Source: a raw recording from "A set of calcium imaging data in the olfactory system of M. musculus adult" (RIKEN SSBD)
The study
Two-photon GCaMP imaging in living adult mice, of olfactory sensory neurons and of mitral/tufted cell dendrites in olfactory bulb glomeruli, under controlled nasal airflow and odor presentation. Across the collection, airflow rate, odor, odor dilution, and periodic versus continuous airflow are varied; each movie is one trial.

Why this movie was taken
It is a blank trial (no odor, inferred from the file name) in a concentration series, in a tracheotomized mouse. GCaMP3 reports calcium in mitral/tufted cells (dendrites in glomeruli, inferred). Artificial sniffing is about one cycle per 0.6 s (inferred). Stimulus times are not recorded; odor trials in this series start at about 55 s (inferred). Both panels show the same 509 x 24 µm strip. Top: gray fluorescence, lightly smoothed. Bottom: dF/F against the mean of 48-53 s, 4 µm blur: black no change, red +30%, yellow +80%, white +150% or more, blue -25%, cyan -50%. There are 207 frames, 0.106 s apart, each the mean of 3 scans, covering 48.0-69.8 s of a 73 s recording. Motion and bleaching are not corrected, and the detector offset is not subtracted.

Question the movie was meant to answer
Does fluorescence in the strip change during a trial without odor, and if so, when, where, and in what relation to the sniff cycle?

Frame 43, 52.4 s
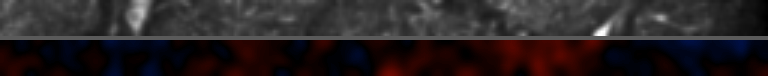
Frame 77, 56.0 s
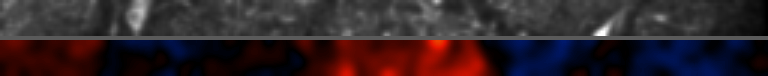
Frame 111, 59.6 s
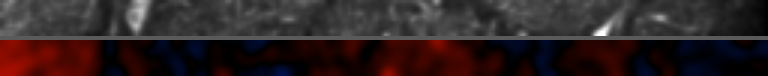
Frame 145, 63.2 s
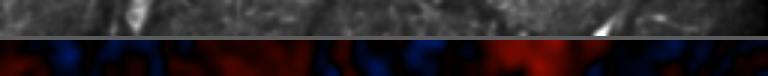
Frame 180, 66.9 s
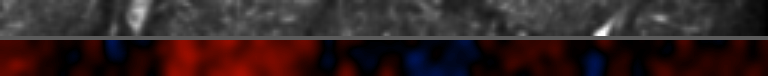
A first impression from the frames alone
Suppression of the right patch lasts as long as the distant far-left response, not the adjacent middle one. Seen: at 54.1 s and 55.4 s the patch is raised together with the neighbouring middle territory, but by 56.0 s the two have opposite signs across a sharp border. The first middle step therefore did not suppress it. The patch stays mostly below baseline until about 62.9 s and is clearly low at 60.4-61.7 s, when the middle response has largely faded but the far-left one is strong. It had eased toward zero near 59.0 s, so there may be two components. Inference: either selective long-range lateral inhibition or direct suppression of this glomerulus by the same stimulus fits the overall duration better than inhibition from the neighbour alone.

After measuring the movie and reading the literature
A dimmed patch outlasts its bright neighbour, once
In one trial labelled as having no odor, a patch of a mouse's smell centre dimmed for about six to seven seconds, roughly as long as a distant patch brightened and longer than its neighbour did, but another patch dimmed too, and the cause could not be tested.

This rests on one event in one trial. The tests that would establish a cause (trials with one excited territory, a stimulus record, imaging of sensory axons) cannot be run here, and no other movie could be opened.

What is seen is solid. A patch right of the middle is below baseline in 10 of 10 sniffs between 56.0 and 61.4 s, within a run of 13, against 11 of 25 sniffs elsewhere with no run above 2. It averages -0.071±0.008 and then -0.040±0.011 before rebounding to +0.064±0.024 (gray-derived scale, about 1.5 times the display). Its sniff modulation roughly halves. The dip survives a change of baseline and appears in all thirds of the strip, so blur, scan averaging or the baseline choice did not create it. In-plane motion is negligible; axial motion and blood-flow effects were not measured.

Does it follow the distant far-left territory rather than the adjacent middle one? In duration, roughly. The middle response ends by about 60 s, the far-left one at 62.0 s and the patch at 62.8 s. When the middle is equally bright, the patch is lower late in the event (-0.044, 5 of 5 sniffs negative) than before it (+0.022, 2 of 5 negative). This argues against instantaneous inhibition by the neighbour. It does not exclude slow inhibition: a neighbour signal with a 1.5 s time constant explains 39% of the variance, against 43% for far-left, an AIC difference of about 2.

Several measurements go against a far-left source. The left-middle territory dims too, in 10 of 10 sniffs, so the effect is not exclusive to this patch. The patch stays low at 62.6 s after far-left has fallen. Within the event it correlates positively with far-left (+0.36) and negatively with the middle (-0.71). Partial correlations are not significant.

I favour a shared stimulus-like window, perhaps leftover odor or a valve change, at about 0.65. This is inference. The left-middle dip begins about one sniff after far-left, which a simple shared step does not explain, and the middle starts rising earlier.

The nearest paper opened found mitral/tufted suppression nearly always matched by lower glutamate input. Others describe suppression growing with excitation and inhibition from scattered glomeruli. What remains new is one instance in a nominal blank trial. The source paper was not found.

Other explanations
1. Inhibition from the adjacent middle territory, with slow build-up and decay. For: deepest dip at the middle's peak; within-event r = -0.71 over 10 sniffs; a leaky version (time constant 1.5 s) has R2 0.39 against 0.43 for FL, AIC difference only about 2. Against: an instantaneous version fits worse (AIC -221.3; FL -225.8; box -228.1), and the matched-level test goes against it. About 0.2 alone; as an added contribution about 0.35.
2. Selective long-range inhibition from FL (centres about 323 um away). For: similar duration; inhibition at a near-constant rate up to 1 mm is published. Against: LM is suppressed too; FL partial correlation p = 0.21; within-event r with FL is positive; patch still low at 62.6 s after FL fell. About 0.08.
3. Spontaneous network-state change. For: nominal blank; early middle rise. Against: square FL window near the series' odor time. About 0.15.
4. Axial motion, focus or light change. For: profile and far right drift by a few percent. Against: sharp opposite-signed borders; in-plane shift at most 0.3 display pixel. Axial motion untested. About 0.05.
5. Blood-flow absorption. For: small amplitude. Against: loss of sniff peaks in the patch. Untested. About 0.05.
Figures for 2 and for the shared window overlap, since FL could act inside a shared window.

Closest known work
Nearest, PMC8059884 (passages opened): mitral/tufted calcium suppression was nearly always accompanied by suppressed glutamate input. Same: glomerular suppression in vivo. Differs: known odors, input imaged. Left as new: only one instance in a nominal blank trial, with duration closer to a distant than an adjacent territory.
PMC11908152 (passages opened): more excitation goes with more suppression in subsets of mitral/tufted glomeruli. Differs: awake, defined odors, many trials.
PMC6367436 (passages opened): strong lateral inhibition from a few scattered glomeruli, similar rate up to 1 mm. Differs: spikes, optogenetic stimulation.
PMC4801895 (passages opened): distance-dependent hyperpolarisation over more than five glomerular diameters, under 50 ms. Differs: far briefer.
PMC7335155 (passages opened): antagonism and inhibitory responses in sensory neurons. Differs: sensory neurons, not mitral/tufted cells.

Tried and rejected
- Regression of the patch: FL R2 0.43, middle 0.35, both 0.45; partial correlations not significant under circular shifts (p 0.21, 0.24).
- Model comparison: FL and box are within 2.3 AIC of each other; the lowest AIC of all models (-230.6) includes box, middle and a common-mode term, so a middle contribution is not excluded.
- Leaky, lagged and thresholded predictors: for the patch, middle with 1.5 s time constant -217.8, FL -219.8 (-220.2 with a threshold); for LM, -267.0 and -269.4 (-271.9). FL is not decisively better.
- My earlier statements that onsets agree within error, and that the patch had opposite signs at matched middle level, were too strong and are withdrawn.
- Second component near 59 s: not accepted.
- In-plane motion as cause: rejected.
- Sliding 3 s step statistic: excursions of +0.071 at 63.9 s and -0.061 at 61.5 s, similar in size to -0.064 at 56.7 s, so single steps are not evidence; the case rests on the sustained run.
- Could processing have made it? Blur of 4 um cannot span territories; averaging 3 scans cannot make a 6 s dip; the dip survives a change of baseline and appears in all thirds of the strip. The uncorrected detector offset changes size, not sign (inference). The excerpt omits 0-48 s and 69.8-73 s, so how often such dips happen is unknown.

